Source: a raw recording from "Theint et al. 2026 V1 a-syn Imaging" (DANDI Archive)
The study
The authors inject primary visual cortex (V1) of Thy1-jRGECO1a mice with alpha-synuclein pre-formed fibrils, which seed aggregates, or a control solution, then image the awake mice through a cranial window over the following months. They ask how cortical alpha-synuclein pathology affects spontaneous and visually evoked activity.

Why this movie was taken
It is one of many recordings, not chosen for its content, and may be uneventful. The mouse is awake and head-fixed before a black screen, with no visual stimulus, 6 months after injection; which injection it got is not stated. Two-photon imaging of upper V1 shows jRGECO1a, a red calcium indicator that brightens in neurons and their processes when they fire; it does not report aggregates. Left: fluorescence, fixed contrast. Right: rise above each pixel's 30th percentile in this clip (dF/F), black 0% to white +78%; faint flickering grain is photon noise. The clip is a 59.6 s excerpt, 0.4 s per frame (four 10 Hz frames averaged), 1.1 µm per pixel, smoothed. Frames were rigidly aligned (shifts up to 5 raw pixels); motion in depth remains and bleaching is uncorrected, so not every brightness change need be calcium.

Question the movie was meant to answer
Without visual stimulation, which cells or processes in this field change in calcium signal, when, how often, and are they separate or together?

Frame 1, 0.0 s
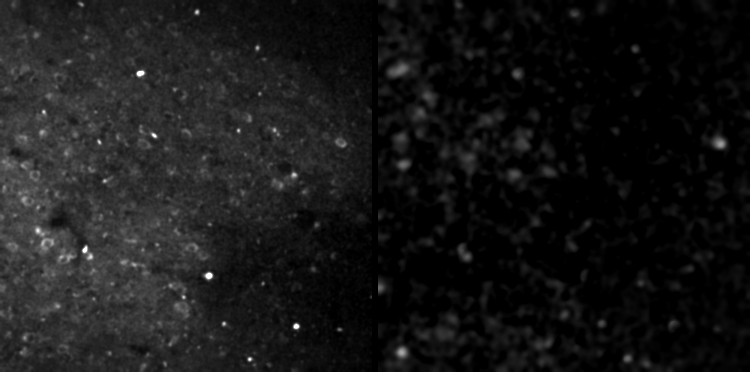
This is a patch of upper V1 in an awake mouse, where excitatory pyramidal cells exchange signals through a dense mesh of dendrites and axons. The Thy1 promoter typically drives jRGECO1a in such cells. Somata appear as small rings because the indicator fills the cytoplasm and is largely kept out of the nucleus; the grainy haze between them is neuropil, and dark gaps are probably vessels. The most intense compact spots may be indicator accumulated in lysosomes, as shown for jRGECO1a in mouse V1 [PMC4846379], or autofluorescence, so brightness alone does not mean firing.

When a neuron spikes, voltage-gated channels admit calcium, and jRGECO1a brightens within tens of milliseconds, then decays over hundreds. Without a stimulus, activity should reflect recurrent input, arousal and movement. The experiment asks whether alpha-synuclein pathology alters that activity, but this animal's injection is unknown.

At the start the network is mostly quiet. Two sites, a ring-shaped soma on the far right and a small soma near the lower-left corner, are each about 40% above their baselines, suggesting recent firing, with a few weaker spots and diffuse neuropil patches mainly on the left. The paired lobes in the close-up coincide with a very bright spot beside a vessel, so slight tissue movement could produce them. One frame cannot show whether any of these rises are synchronous.

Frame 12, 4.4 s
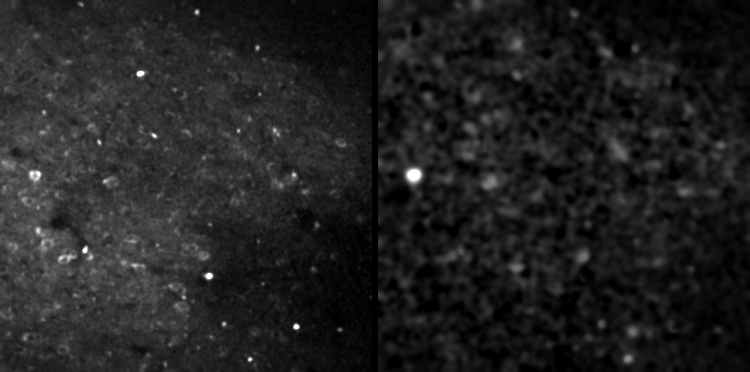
Two neighbouring somata, probably pyramidal cells, fire overlapping but separately timed bursts out of a quiet network. After the field falls almost silent at 1.6 s, the soma near the left edge rises at 2.4 s, is back at baseline by 3.2 s, then fires a much larger burst: about 75% above baseline at 3.6 s, 155% at 4.0 s and still 100% at 4.4 s. The return to baseline separates two bursts, and the second probably involves repeated spikes that keep reloading calcium. The second soma, about 85 µm away, is at baseline at 2.8 s, rises from 3.2 s, peaks at 4.0 s and has nearly decayed by 4.4 s. Their peaks coincide within a frame, so shared drive is possible, but this cell starts earlier and stops sooner, which a single brief volley would not predict.

A faint rise spreads across the neuropil at 2.4–2.8 s and again, more strongly, at 4.4 s. Focus-sensitive landmarks change little at 4.4 s, so common input, perhaps linked to arousal, explains the haze better than a shift in depth. The paired lobes return at 1.6 s amid silence, keeping motion the likelier explanation for them.

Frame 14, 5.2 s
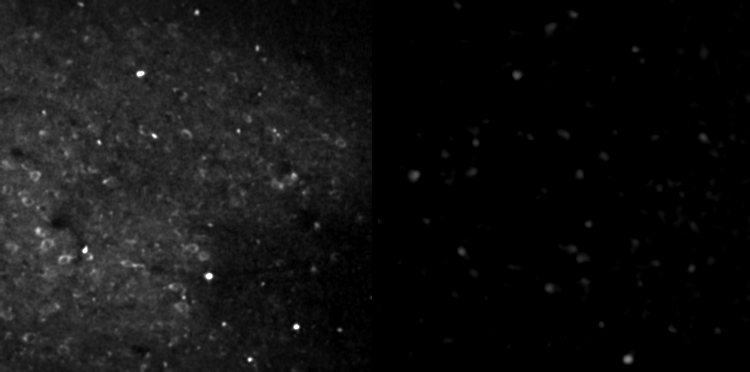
The strongly active left-edge neuron is ending its burst and clearing calcium. Its signal falls from about 100% above baseline at 4.4 s to 47% at 4.8 s and a weak 28% at 5.2 s, halving in roughly 0.35 s. In anaesthetised V1, reported mean half-decays are 0.11–0.18 s in Thy1-jRGECO1a lines [PMC6181368] and about 0.39 s after viral expression [PMC4846379], so clearance of a large calcium load alone could explain this fall, although a few tapering spikes could also slow it. The soma is still a sharp ring at 5.2 s, so loss of focus is unlikely.

The neuropil rise collapses below baseline by 5.2 s, a swing of about 16% in 0.8 s. Focus-sensitive landmarks hold steady through it, so lapsing shared input is the likelier cause. The many small, weak spots at 5.2 s should not be read as a synchronous volley: some match resting rings, and two of the clearest sit on steadily very bright compact bodies. A brief elongated rise beside the dark, probable vessel at 4.8 s is gone one frame later, so a short calcium event and movement at the vessel edge both remain possible.

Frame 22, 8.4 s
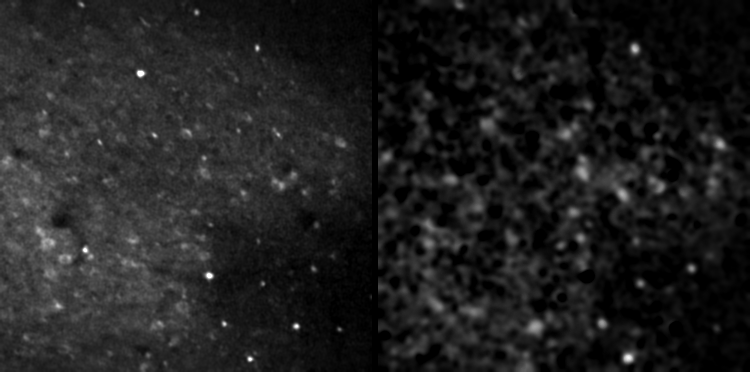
The network leaves its lull for a more active state, with a broad neuropil rise and a few cells active on separate schedules. Between 5.6 and 6.4 s the haze brightens across much of the field while many somata stay sharp, so shared synaptic input, perhaps linked to arousal, is plausible. Two neighbouring ring-shaped somata near the brightest compact body below centre brighten at 6.4 s; one weakens by 6.8 s, while the other stays modestly raised to 7.2 s and rises again at 8.0 s.

The far-right soma, probably the one active at the start, is already elevated at 7.2 s, brighter at 8.0 s and lower by 8.4 s, consistent with renewed spiking. A central soma fires at 7.6 s. A compact spot on the left, either a soma or a process, rises at 7.6 s, peaks at 8.0 s and is mostly gone at 8.4 s. Its peak coincides with the far-right soma's, but their time courses differ, so a common volley is not established.

The stronger haze at 8.4 s is less trustworthy: rings blur, the bright body beside the right vessel dims while others brighten, and focus-sensitive landmarks are further from their usual brightness than at any earlier time, indicating tissue movement in depth.

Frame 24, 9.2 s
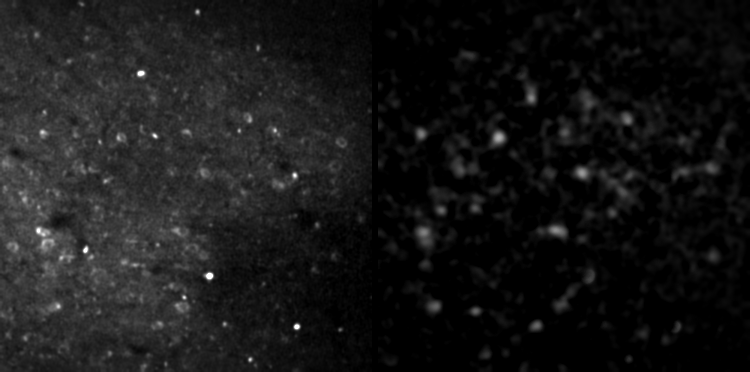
Many neurons peak together at 8.8 s, the strongest co-activation so far. About eleven somatic sites are raised at once, slightly more than the same cells firing independently would usually produce in their busiest moment. A central soma and one below and to its right reach the display ceiling, one near the lower edge and another in the upper right are almost as strong, and an upper central soma and a site beside the left vessel join them. The central soma has been active since 7.6 s, and it, its neighbour and the lower site were raised at 8.4 s, so recruitment builds over at least one frame, as shared input would predict.

By 9.2 s all have dimmed. The central and upper-right somata remain sharp rings as they do so, which fits calcium clearance better than loss of focus. The other two lose definition, so their falls are less certain. With 0.4 s frames, "together" does not mean simultaneous spikes.

Tissue movement in depth is greatest one frame before this peak and then settles at a slightly different plane. The peak therefore does not simply track the displacement, but newly focused cells may swell the count. The movement may also be a sign that the animal stirred, with arousal recruiting the cells. New weak spots at 9.2 s, where rings have appeared, are poor evidence of firing.

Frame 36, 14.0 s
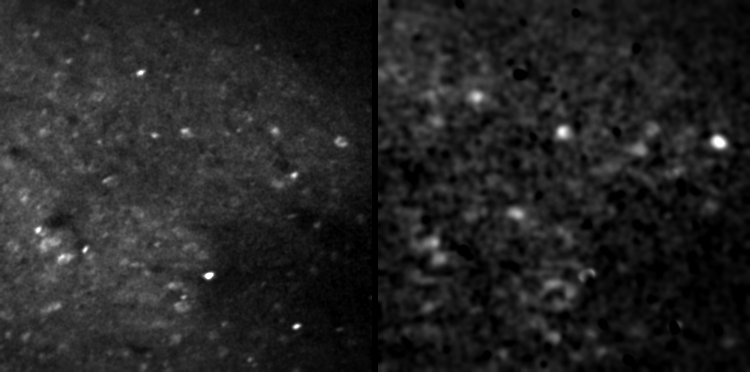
The network falls back to sparse firing after the 8.8 s co-activation, with single neurons taking turns. A ring-shaped soma in the lower right rises at 9.6 s, peaks at 10.0 s, is still strong at 10.4 s and is only weakly raised by 10.8 s, as a burst spanning more than one frame would predict. Below the left vessel, two adjacent cells appear to alternate: one is at the ceiling at 10.4 s and fades to baseline at 11.6 s as its neighbour peaks, then fires again at 12.4 s and is quiet by 12.8 s. Another soma, lower and nearer the centre, peaks at 13.2 s and is gone by 14.0 s, while one between it and the vessel stays moderately raised from 13.2 to 14.0 s.

At 14.0 s the far-right soma, already weakly raised at 13.2 s, reaches the ceiling, probably firing again. An upper central soma also brightens sharply, while an upper-left site active at 11.6–12.4 s returns. This is a possible co-activation, but a weak one: many rings blur and several compact bodies dim as haze spreads, so tissue movement blurs this frame and may distort the general rise.

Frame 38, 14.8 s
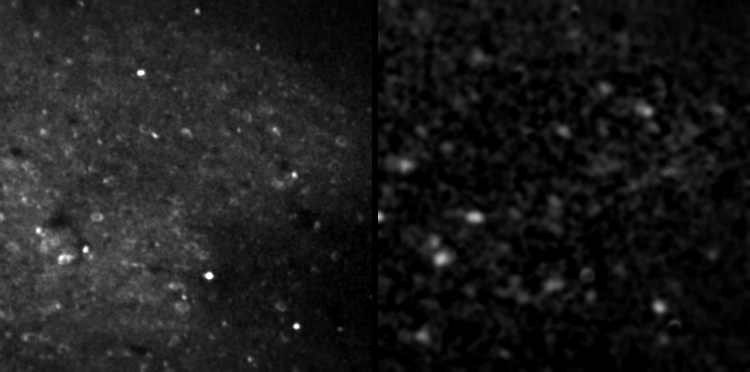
The cells active at 14.0 s fall quiet on different schedules, so even if they shared an input, their calcium transients differ in duration. The far-right soma drops from the ceiling to a weak signal by 14.4 s while its ring stays sharp, as expected when spiking stops and pumps clear the calcium. The upper central soma stays strong at 14.4 s and is nearly down by 14.8 s, suggesting that it spiked slightly longer. The upper-left site is already lost in the haze at 14.4 s.

The neuropil stays about 10% above baseline at 14.4 s, now with sharp rings, so the field-wide rise is probably real shared input and not only blur; it falls to a few percent by 14.8 s.

Other sites take over. A soma just right of the left vessel, weakly raised at 14.4 s, is clearly bright at 14.8 s, and an upper-right site is elevated in both frames; both probably reflect spiking. The lower-right soma that fired at 10.0 s rises by about 60% at 14.8 s from baseline one frame earlier, probably a new burst. The site beside the vessel overlaps a steadily bright body and is more ambiguous.

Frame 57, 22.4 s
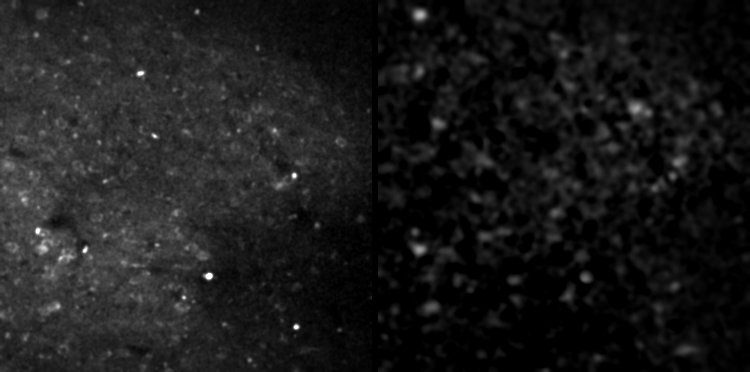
The network runs mostly through single-cell turns, interrupted at 19.2 s by a group that rises together. At 15.2 s a left-edge site and a soma in the lower left-centre are bright, and the soma above and right of the left vessel is moderately raised at 15.6–16.4 s. A soma between the left vessel and the centre stays raised through 16.4–18.8 s with its peak at 17.2 s, which implies continued spiking, not decay alone. The site below the left vessel peaks briefly at 17.6 s while adjacent bodies hold steady, so firing is likelier than movement.

At 19.2 s five sites brighten in one frame: a ring-shaped soma right of the right vessel, one below centre, one at the left vessel, one near the lower edge and the upper central soma. Three of these, near the lower edge, at the left vessel and upper central, were strong at 8.8 s, and the others were more weakly raised at 8.8–9.2 s, so part of that co-active group may have been recruited again. The rings are already visible before and after, so firing explains the rise better than focus.

Most are down by 19.6 s. The upper central soma then reaches the ceiling alone at 20.4 s, and one near the upper-left corner fires at 22.0 s, fading by 22.4 s. A bright upper-right body at 21.6 s coincides with a smeared frame and is ambiguous.

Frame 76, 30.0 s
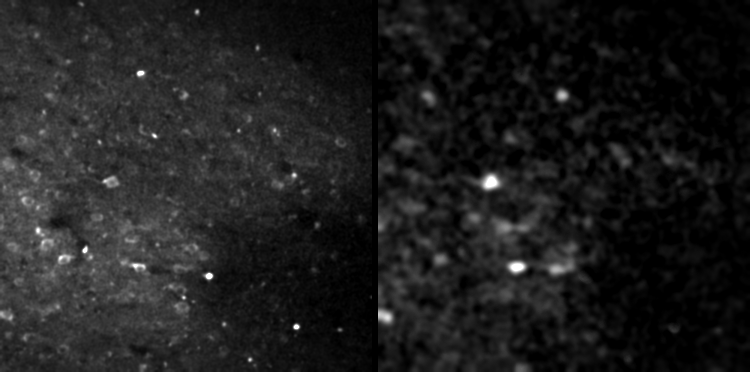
The network alternates between small co-active groups and single-cell turns. At 23.2 s a soma near the lower edge and a ring-shaped soma right of the right vessel approach the ceiling, while the left-vessel site, one below centre and the upper central soma rise with them. This is largely the set that rose at 19.2 s, and five sites overlap with 8.8 s, more repetition than independent firing would usually give, so these cells may share drive. The right-hand soma was already raised at 22.8 s, so onset is not strictly synchronous.

After a smeared frame at 24.4 s, a soma beside the left vessel fires at 24.8–25.2 s. At 27.6 s two cells flanking the left vessel appear as bright rings for one frame, together with the soma above and to its right. The field is nearly silent at 28.8 s.

A wider cluster builds from 29.6 s, when a lower-left edge cell and a soma between the vessel and the brightest body are already strong. At 30.0 s the latter saturates, as does the soma above and right of the vessel, which fired separately at 27.6 s, and an upper central soma joins. Haze rises mainly in the left and lower field, as shared input would predict. Rings are sharp and landmarks steady from 29.2 s, so movement is a poor explanation for these rises.

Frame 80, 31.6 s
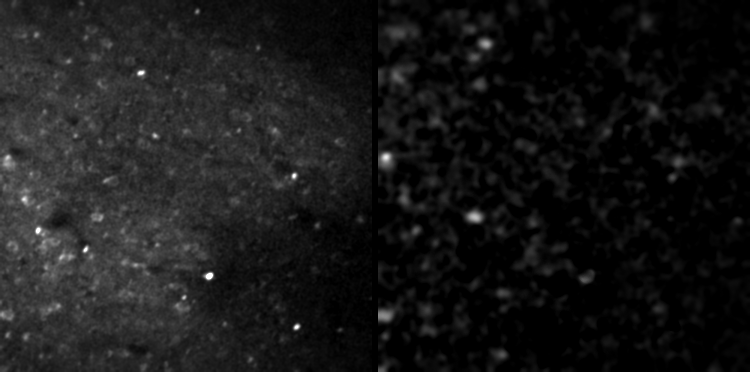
The co-activation at 30.0 s proves to be a loose cluster of bursts, not one synchronous volley. The site between the vessel and the brightest body is nearly at baseline by 30.4 s, while the soma above and to the right of the vessel stays at the ceiling, the upper central soma climbs, and a cell just below the vessel, only weakly raised before, peaks. Shared drive could recruit cells at slightly different moments, but chance overlap remains possible.

By 30.8 s these signals are falling, and the soma above the vessel is at baseline by 31.2 s, consistent with spiking ending and calcium being cleared. A neuron at the lower-left corner saturates briefly at 30.8 s.

Turn-taking then resumes: a soma right of the vessel emerges at 31.2 s and is brighter at 31.6 s, when a left-edge soma also rises. Haze is low by then, but softened rings and dimmer small bodies mean that some quieting is movement in depth; the crescent on the brightest body probably is too.

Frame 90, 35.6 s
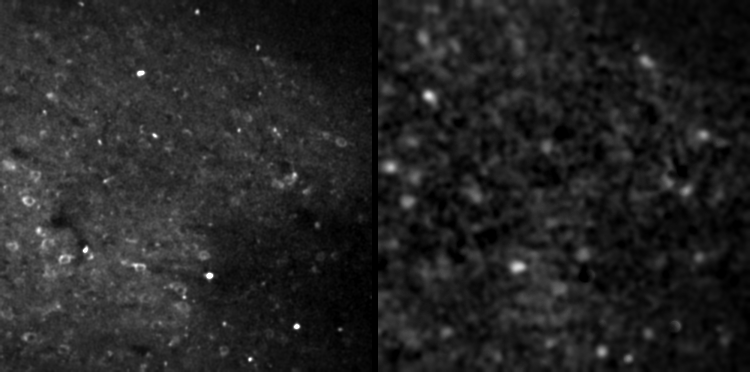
The far-right soma fires a brief burst on its own, the clearest single-cell event here. The field falls nearly silent at 34.4 s, when this cell shows only a trace of signal. It reaches the ceiling at 34.8 s and is already weak at 35.2 s and near baseline by 35.6 s, with its ring recognisable throughout, so calcium entry and clearance explain this better than focus. It is probably the neuron seen active at the start and near 8 and 14 s, making it a repeat firer, at irregular intervals.

Before that, the soma right of the vessel is quiet by 32.4 s, while the left-edge soma saturates at 32.0 s and is gone by 32.8 s. Several weak sites scattered across the left and centre rise at 33.6 s, probably modest separate activity or weak shared input.

At 35.6 s a looser set rises with about 10% neuropil brightening over the whole field: an upper-left soma also raised at 32.8 s, left-edge cells, one near the lower edge, and the soma between the left vessel and the brightest body, which began at 35.2 s and saturated at 30.0 s. Focus-sensitive landmarks do not change from 34.8 to 35.6 s, so shared input fits better than movement in depth, although the number of cells is no more than chance overlap could give.

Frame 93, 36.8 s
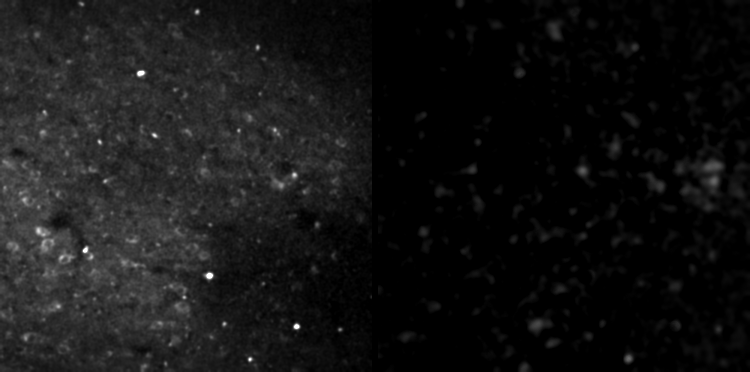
The network falls nearly silent, passing through one modest single-cell event. The soma beside the brightest compact body, weakly raised at 35.6 s, is brighter at 36.0 s and at baseline by 36.4 s. Its ring is clear at the peak, so a brief burst is likely.

Most of the scattered 35.6 s sites, including the left-edge and below-centre ones, are lost by 36.0 s, and the upper-left site is only a trace, while a soma near the lower edge lasts through 36.0 s. The imaging plane is steady across these frames, so such short rises fit brief calcium transients. Neuropil haze is raised along the lower field at 36.0 s, then fades.

By 36.8 s most neuropil is at or below its baseline, as expected if shared input lapses. Left and far-right rings have softened slightly and focus-sensitive landmarks shift a little, so movement in depth may deepen the apparent silence, but only modestly. A weak patch near the right edge persists from 36.4 s; it could be local neuropil activity or tissue entering focus.

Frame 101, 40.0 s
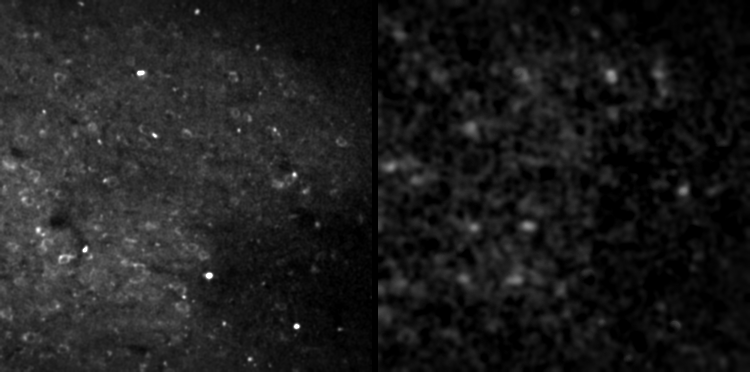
The network leaves its lull, first through two neurons and then through a loose, wider group. At 38.0 s an upper-left soma peaks strongly above a broad neuropil rise, while a weaker ring-shaped soma below and to its right rises too. Both are much weaker by 38.4 s, as expected after brief bursts, but the upper-left cell keeps a weak signal and strengthens again by 39.6 s, probably through renewed spiking.

At 39.6 s an upper soma right of centre, two left-edge sites and a lower-right soma are also active. The lower-right cell is quiet by 40.0 s, whereas the upper soma persists, and two sites right of the left vessel now emerge. This staggered recruitment with widespread haze fits shared input, perhaps arousal, better than one synchronous volley. Sharp upper rings at 40.0 s make simple defocus a poor explanation for the haze, but some cells near the vessel have lost their rings since 36.8 s, so movement in depth still contributes.

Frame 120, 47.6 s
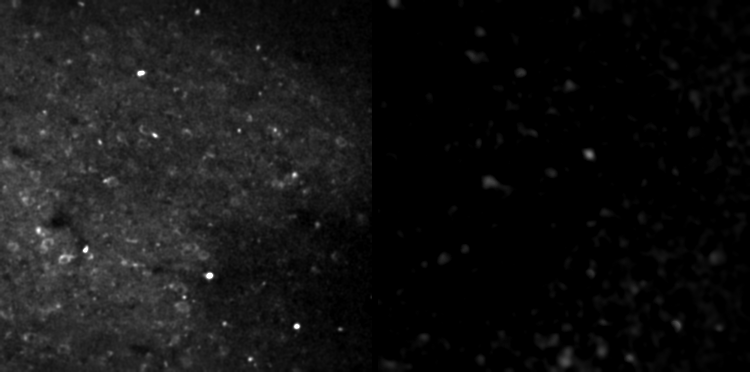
The network returns to single-cell turn-taking, then falls almost silent. At 41.2 s, as the two sites right of the left vessel fade, the far-right soma fires again with its ring sharp, leaving a weak signal to 42.8 s. The neuron at the extreme lower-left corner saturates alongside it, as at 30.8 s, but the distance between them and this single overlap do not show coupling.

Different cells follow. An upper soma left of centre stays raised from 42.4 to 44.0 s, and a ring-shaped soma by the right vessel fires at 42.8 and 44.0 s. At 44.0 s the two cells flanking the left vessel appear together as rings for one frame, just as at 27.6 s, while the imaging plane is steady, so paired firing is likelier than movement. The strongest event is an upper-left soma that doubles its brightness at 44.4 s and stays half as raised to 45.2 s, implying further spikes. The soma beside the brightest compact body then builds from 45.6 to a peak at 46.0 s. At 46.4 s this cell is fading, with a left-edge soma and an upper-left one also raised.

By 47.6 s only weak spots remain and neuropil drops about 5% below baseline. Landmarks hold their brightness, so this silence probably reflects lapsing shared input.

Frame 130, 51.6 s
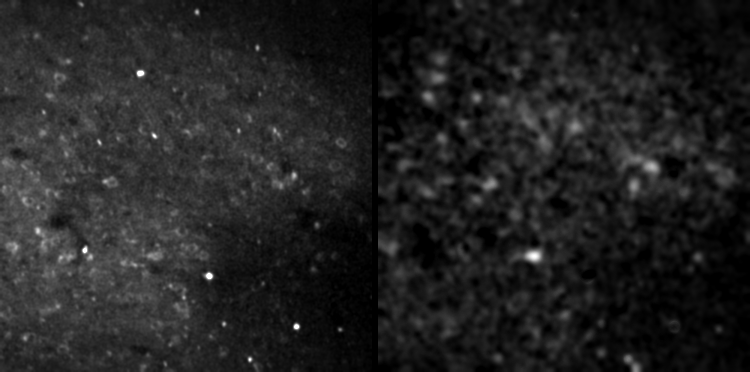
The network leaves its silence through small groups that change membership from frame to frame. A compact central spot peaks alone at 48.0 s and fades by 48.4 s. By 49.6 s an upper-left soma, one left of centre and the ring-shaped soma beside the brightest compact body have risen within a wider haze. At 50.0 s the first two are down and the soma above and right of the left vessel becomes the strongest, then is nearly quiet at 50.4 s. The soma beside the body dips at 50.0 s and rises again at 50.4 s, so it probably fired two bursts. The far-right soma rises only weakly, around 49.6 and 50.8 s.

At 51.2 s another group appears: a soma right of the left vessel, a sharp ring by the right vessel, an upper-left one and an elongated cell below centre. The last becomes the brightest site at 51.6 s as neuropil rises about 8% over the whole field. Focus-sensitive landmarks barely change between 50.8 and 51.6 s, so shared input, perhaps arousal, explains the surge better than movement in depth. Softer rings by the left vessel are expected when the neuropil around them brightens, although small tissue shifts by the right vessel cannot be excluded.

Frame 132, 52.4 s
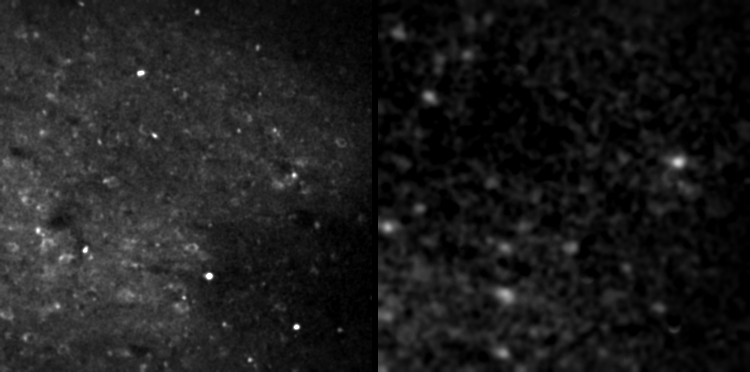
The broad surge peaks and then fades: neuropil is about 10% above baseline at 52.0 s and about half that at 52.4 s, making this a wave of roughly a second and not a single-frame flash. The elongated cell below centre is already at baseline by 52.0 s, after two bright frames. Focus-sensitive landmarks show the same plane as before, so its burst probably ended while the wider input continued.

The lower-left field holds the better candidates for firing. A soma below the left vessel and a sharp ring further right rise at 52.0 s and are down by 52.4 s, while a diffuse patch beside that ring stays up in both frames, perhaps a neuron just outside the focal plane. An upper-left corner site also lasts both frames, while another upper-left spot appears only at 52.0 s.

The strongest site at 52.4 s, already raised at 52.0 s, is a soft glow without a ring beside the right vessel, so an out-of-plane cell and vessel-edge movement both remain possible. Neuropil falls most in the upper field, as lapsing shared input could explain; a small depth shift at 52.4 s may add to it.

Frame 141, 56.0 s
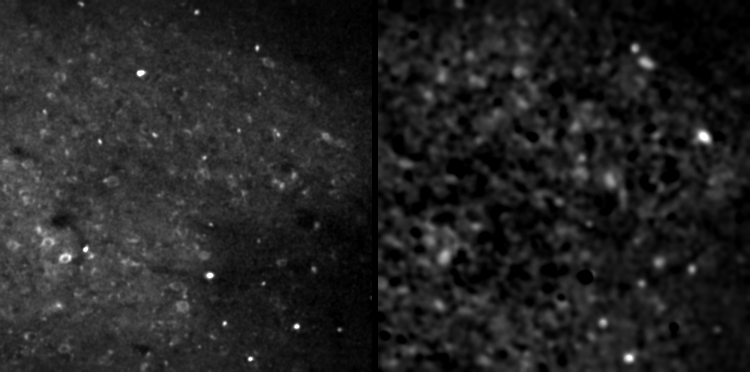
The network passes through a brief silence, then bursts in a changing sequence around the left vessel. At 52.8 s upper-field neuropil falls to baseline while the far-right ring stays sharp, so defocus alone is a poor explanation. One upper-left soma stays active from 52.4 to 53.6 s, probably through repeated spiking.

At 53.2 s the soma above and right of the vessel and the one below it jump to the ceiling together. The lower one stays there at 53.6 s, when the soma right of the vessel saturates and the first is already fading, so recruitment is staggered. All are low by 54.4 s. A different pair, below the vessel and in the lower left-centre, fires at 54.0 s. The soma below the vessel climbs again from 54.8 s to a second peak at 55.2 s, then weakens by 56.0 s with its ring sharp, which fits separate bursts with calcium clearance between. The soma right of the vessel recovers only partly, so their coupling is loose. A lower-right soma fires at 54.8–55.2 s, a lower central one mainly at 54.8 s, and an upper-left one saturates at 55.2 s.

The 56.0 s pattern is less secure: several compact bodies brighten together while others dim, indicating movement in depth. The strongest upper-right site may be a firing soma or one entering focus.

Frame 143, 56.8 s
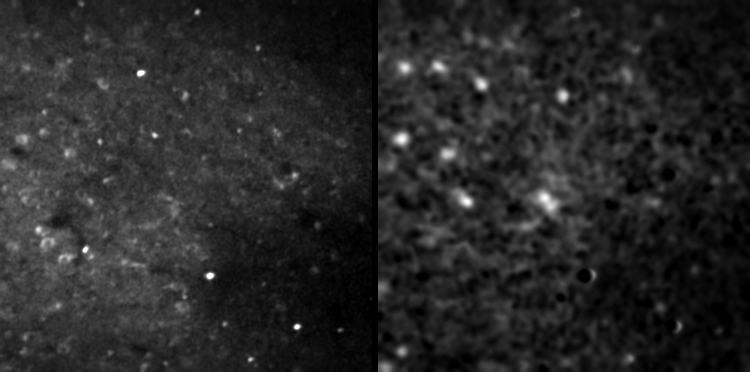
A set of about eight upper-left and central sites lights up together at 56.8 s, probably a co-activation that follows a movement of the tissue. Depth displacement is greatest at 56.0 s, still large at 56.4 s and mostly reversed by 56.8 s, when the sites are brightest, whereas cells merely carried into focus should follow the displacement. Several are whole somata, and at least four have risen earlier in steadier planes: the upper-left soma seen at 44.4 and 55.2 s, the upper central one seen at 30.0–30.4 s, one above the left vessel seen near 41 s and a left-edge cell seen at 33.2 s. Neuropil is also about 12% above baseline, the highest yet, as strong shared input would predict. The animal may have stirred, with arousal recruiting these cells, but behaviour was not recorded here.

Recruitment spans two frames: the upper central soma and one above and right of the left vessel are already raised at 56.4 s. Not every site is secure. The uppermost left patch is diffuse and replaces a ring, and the oblique central streak at 56.4 s becomes a paired patch without clear outline, so tissue entering focus may contribute to these.

The upper-right site loses most of its signal by 56.4 s as its ring also fades, so whether it fired remains unresolved.

